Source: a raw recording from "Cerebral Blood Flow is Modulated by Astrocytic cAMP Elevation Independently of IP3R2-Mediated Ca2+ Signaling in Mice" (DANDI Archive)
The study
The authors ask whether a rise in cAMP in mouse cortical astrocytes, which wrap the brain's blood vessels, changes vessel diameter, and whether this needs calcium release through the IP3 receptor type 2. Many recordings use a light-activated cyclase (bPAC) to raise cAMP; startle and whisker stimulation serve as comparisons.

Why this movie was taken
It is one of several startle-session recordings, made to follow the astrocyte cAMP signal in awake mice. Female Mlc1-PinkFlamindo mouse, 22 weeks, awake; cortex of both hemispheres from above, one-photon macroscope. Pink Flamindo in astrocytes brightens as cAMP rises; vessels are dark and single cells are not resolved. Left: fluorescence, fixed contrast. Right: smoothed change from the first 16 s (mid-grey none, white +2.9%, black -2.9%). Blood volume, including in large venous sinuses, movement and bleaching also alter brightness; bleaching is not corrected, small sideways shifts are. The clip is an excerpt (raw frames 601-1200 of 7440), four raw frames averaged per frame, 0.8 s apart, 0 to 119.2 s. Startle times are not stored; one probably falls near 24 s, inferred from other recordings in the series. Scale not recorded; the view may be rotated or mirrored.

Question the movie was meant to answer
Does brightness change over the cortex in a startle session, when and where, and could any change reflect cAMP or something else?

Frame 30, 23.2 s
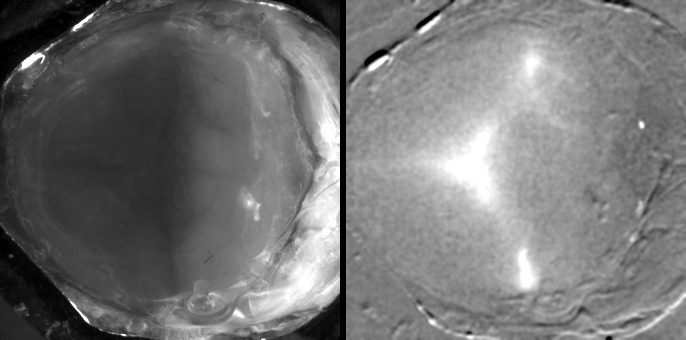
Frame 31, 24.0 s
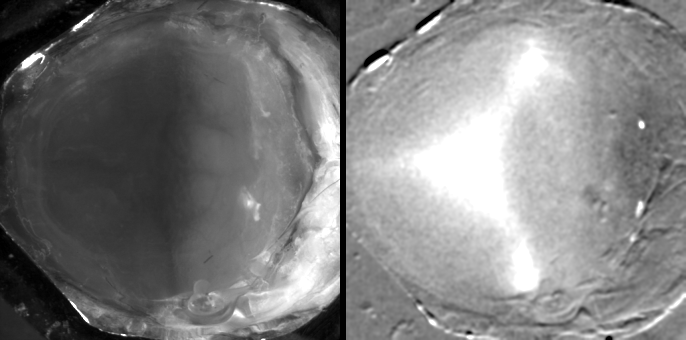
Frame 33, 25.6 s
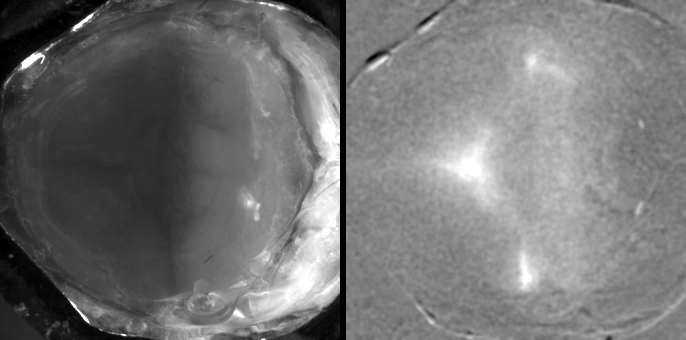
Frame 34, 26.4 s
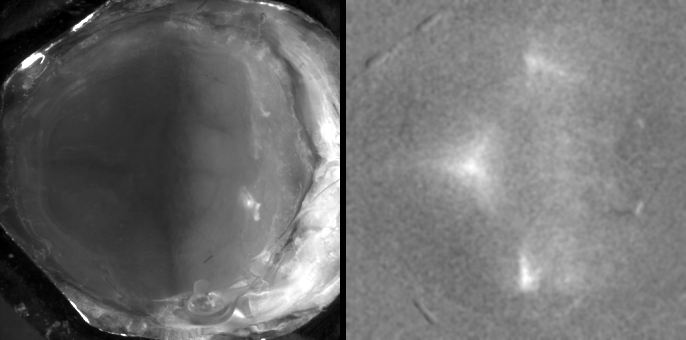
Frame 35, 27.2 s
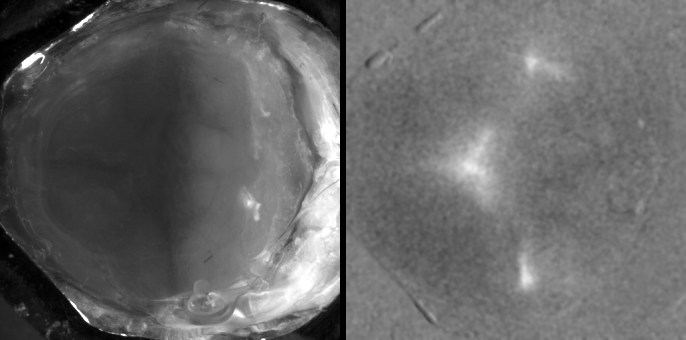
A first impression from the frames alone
The sinuses brighten in two distinct patterns: a blurred triangle with lit arm ends, then a sharp continuous Y. Seen: during movement (23.2-27.2, 75.2, 98.4-101.6, 108.0-109.6 s) the signal is a broad three-pointed patch at the junction plus two spots at the lateral arm ends, and at lower amplitude the middle of each arm stays dim. Seconds later (30.4-42, 84-88, 112-119 s) it becomes a narrow line running along the full arms, with a weaker rim edge. Inference: these are probably two processes, not one fading signal. The triangle could be pressure or dural and fluid-film displacement where the sinus is widest or least supported. The Y follows the vessel lumen, as less or better-oxygenated blood would. A single cause, emptying, would be expected to light the same segments each time. The fixed proportions of the triangle suggest a mechanical site. Display clipping exaggerates its size at 24.0 s but does not explain the unlit mid-arms at 27.2 or 75.2 s.

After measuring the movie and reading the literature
Two brightening patterns in a mouse's venous sinuses
In one awake mouse the large veins over the brain repeatedly brightened at their meeting point and at the outer end of a side branch, and three times also along the whole branch several seconds after such an event, so one fixed picture does not describe the signal, though its cause is untested and is more likely blood than astrocyte cAMP.

First, what counts against the finding. The triangle with lit arm ends is clear in 1 of 5 awake animals. Factorisation, the first reader's own test, is inconclusive: a synthetic movie with a single sinus map gains almost as much from a third component (34% against 39%). No test here can identify a cause, because one 560 nm channel mixes blood volume, oxygenation and brain displacement.

What is seen in this movie holds. Using unclipped values, 10 of 13 brightness peaks at the confluence leave the middle of the lower arm at a quarter of the confluence or less, while its end lights up. In three phases, near 33, 85 and 113 s, the mid-arm reaches 0.7 to 1.2 of the confluence. Changing the flank distance gives 8 of 11 and 8 of 13. A single map learnt on the first event fits the second with R2 0.75, where a synthetic one-map movie reaches 0.95. Blurring the Y does not yield the triangle, image shifts explain 4-12%, and the rim does not soften.

Several words of the first reader need narrowing. The triangle is not tied to visible movement: 3 of 10 peaks have clearly raised rim motion. It is hardly wider than the Y at its peak, and its proportions vary. Each Y follows a triangle by about 4-9 s, but most small triangles are not followed by a Y.

In the four other animals the early map also departs from the late one, but by 5-10% of variance, against under 1% within the late phase, and a different segment leads in each. The control recording shows another field.

Processing is an unlikely source. Averaging four frames and correcting shifts could smear a jolt, but most triangle peaks come with a quiet rim. Clipping exaggerated breadth only. Division by dim baseline contributes partly. The excerpt covers 600 of 7440 raw frames, so the counts are for two minutes.

The likeliest account is a fast loss or displacement of venous blood, then at times a lumen-wide blood change. Oxygenated outflow is weakened as the second cause, because the lower arm rises with or before the tissue. One emptying process with local delays remains a serious rival. Astrocyte cAMP is unlikely given onset and shape.

The nearest paper opened, PMC11931294, already reports an early haemoglobin fall in sagittal draining veins at locomotion onset, with a later rise. Left as new is only the change in map along the sinus. The source article was not readable; its record warns of a Y-shaped blood signal. The practical point, for this recording, is that one sinus template would not remove the contamination.

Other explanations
1. One emptying process with segment-dependent size and timing (about 30%). For: whole-field r of early and late maps 0.87; NMF gain no bigger in kind than in a one-map synthetic; in 212 and 210 most variance is shared. Against: one fixed map fails held-out (0.75 against 0.95). A process with local lags is not excluded.
2. Residual motion or defocus as main cause (about 10%). Against: optical terms explain 4-12%, blur does not help, most triangle peaks occur with a quiet rim. For: the rim is skull; brain movement beneath it is invisible.
3. Display clipping: rejected for the split, which remains in unclipped data; it did exaggerate breadth.
4. Dim background or additive light: inverse brightness explains 31-44%, a partial contribution; absolute changes show the same contrast.
5. Astrocyte cAMP (under 5%). Against: onset within one frame, sinus shape; a published air-puff startle gave no detectable cortical cAMP rise. The slow broad rise on the right half was not tested.

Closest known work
PMC11931294 is nearest (opened, passages and Results). Same: awake mice; draining veins of the sagittal sinus lose total haemoglobin at locomotion onset, then exceed baseline, while meningeal veins show only the fall; PCA separated vessel responses; intracranial pressure suggested. Differs: one barrel-cortex window, four-wavelength reflectance, and in the passages read no confluence or transverse arms and no early-late comparison along one sinus. Left as new: only that the map along the sinus changes between phases.
PMC4181491 (opened): most dural vessels constrict in locomotion (29 vessels, about -11%), pial vessels dilate. Differs: two-photon, single vessels.
PMC6981284 (opened, passages): Pink Flamindo in awake startle, no cAMP rise. Differs: two-photon cells, no sinus.
PMC10487464 (opened, passages): same laboratory, macroscope, startle-related arteriole dilation. No sinus result seen in the passages returned.

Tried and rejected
NMF as proof of two sinus maps (a synthetic one-sinus-map movie gains nearly as much). Blur of the Y at sigma 4-32 px; gradient, scaling, rotation, Laplacian and inverse-brightness regressors. Flow direction from Y latency: half-rise 31.2-32.8 s, too coarse at 0.8 s. Arteries and veins as separate pial sets: dark and bright pixels overlap 185 against 22 expected. My earlier wording that the Y rises 3-5 s after tissue is darkest was wrong: half-rise is about 2-5 s after the tissue minima in event 1 and 1-2 s in event 2, and the sinus does not lag tissue.

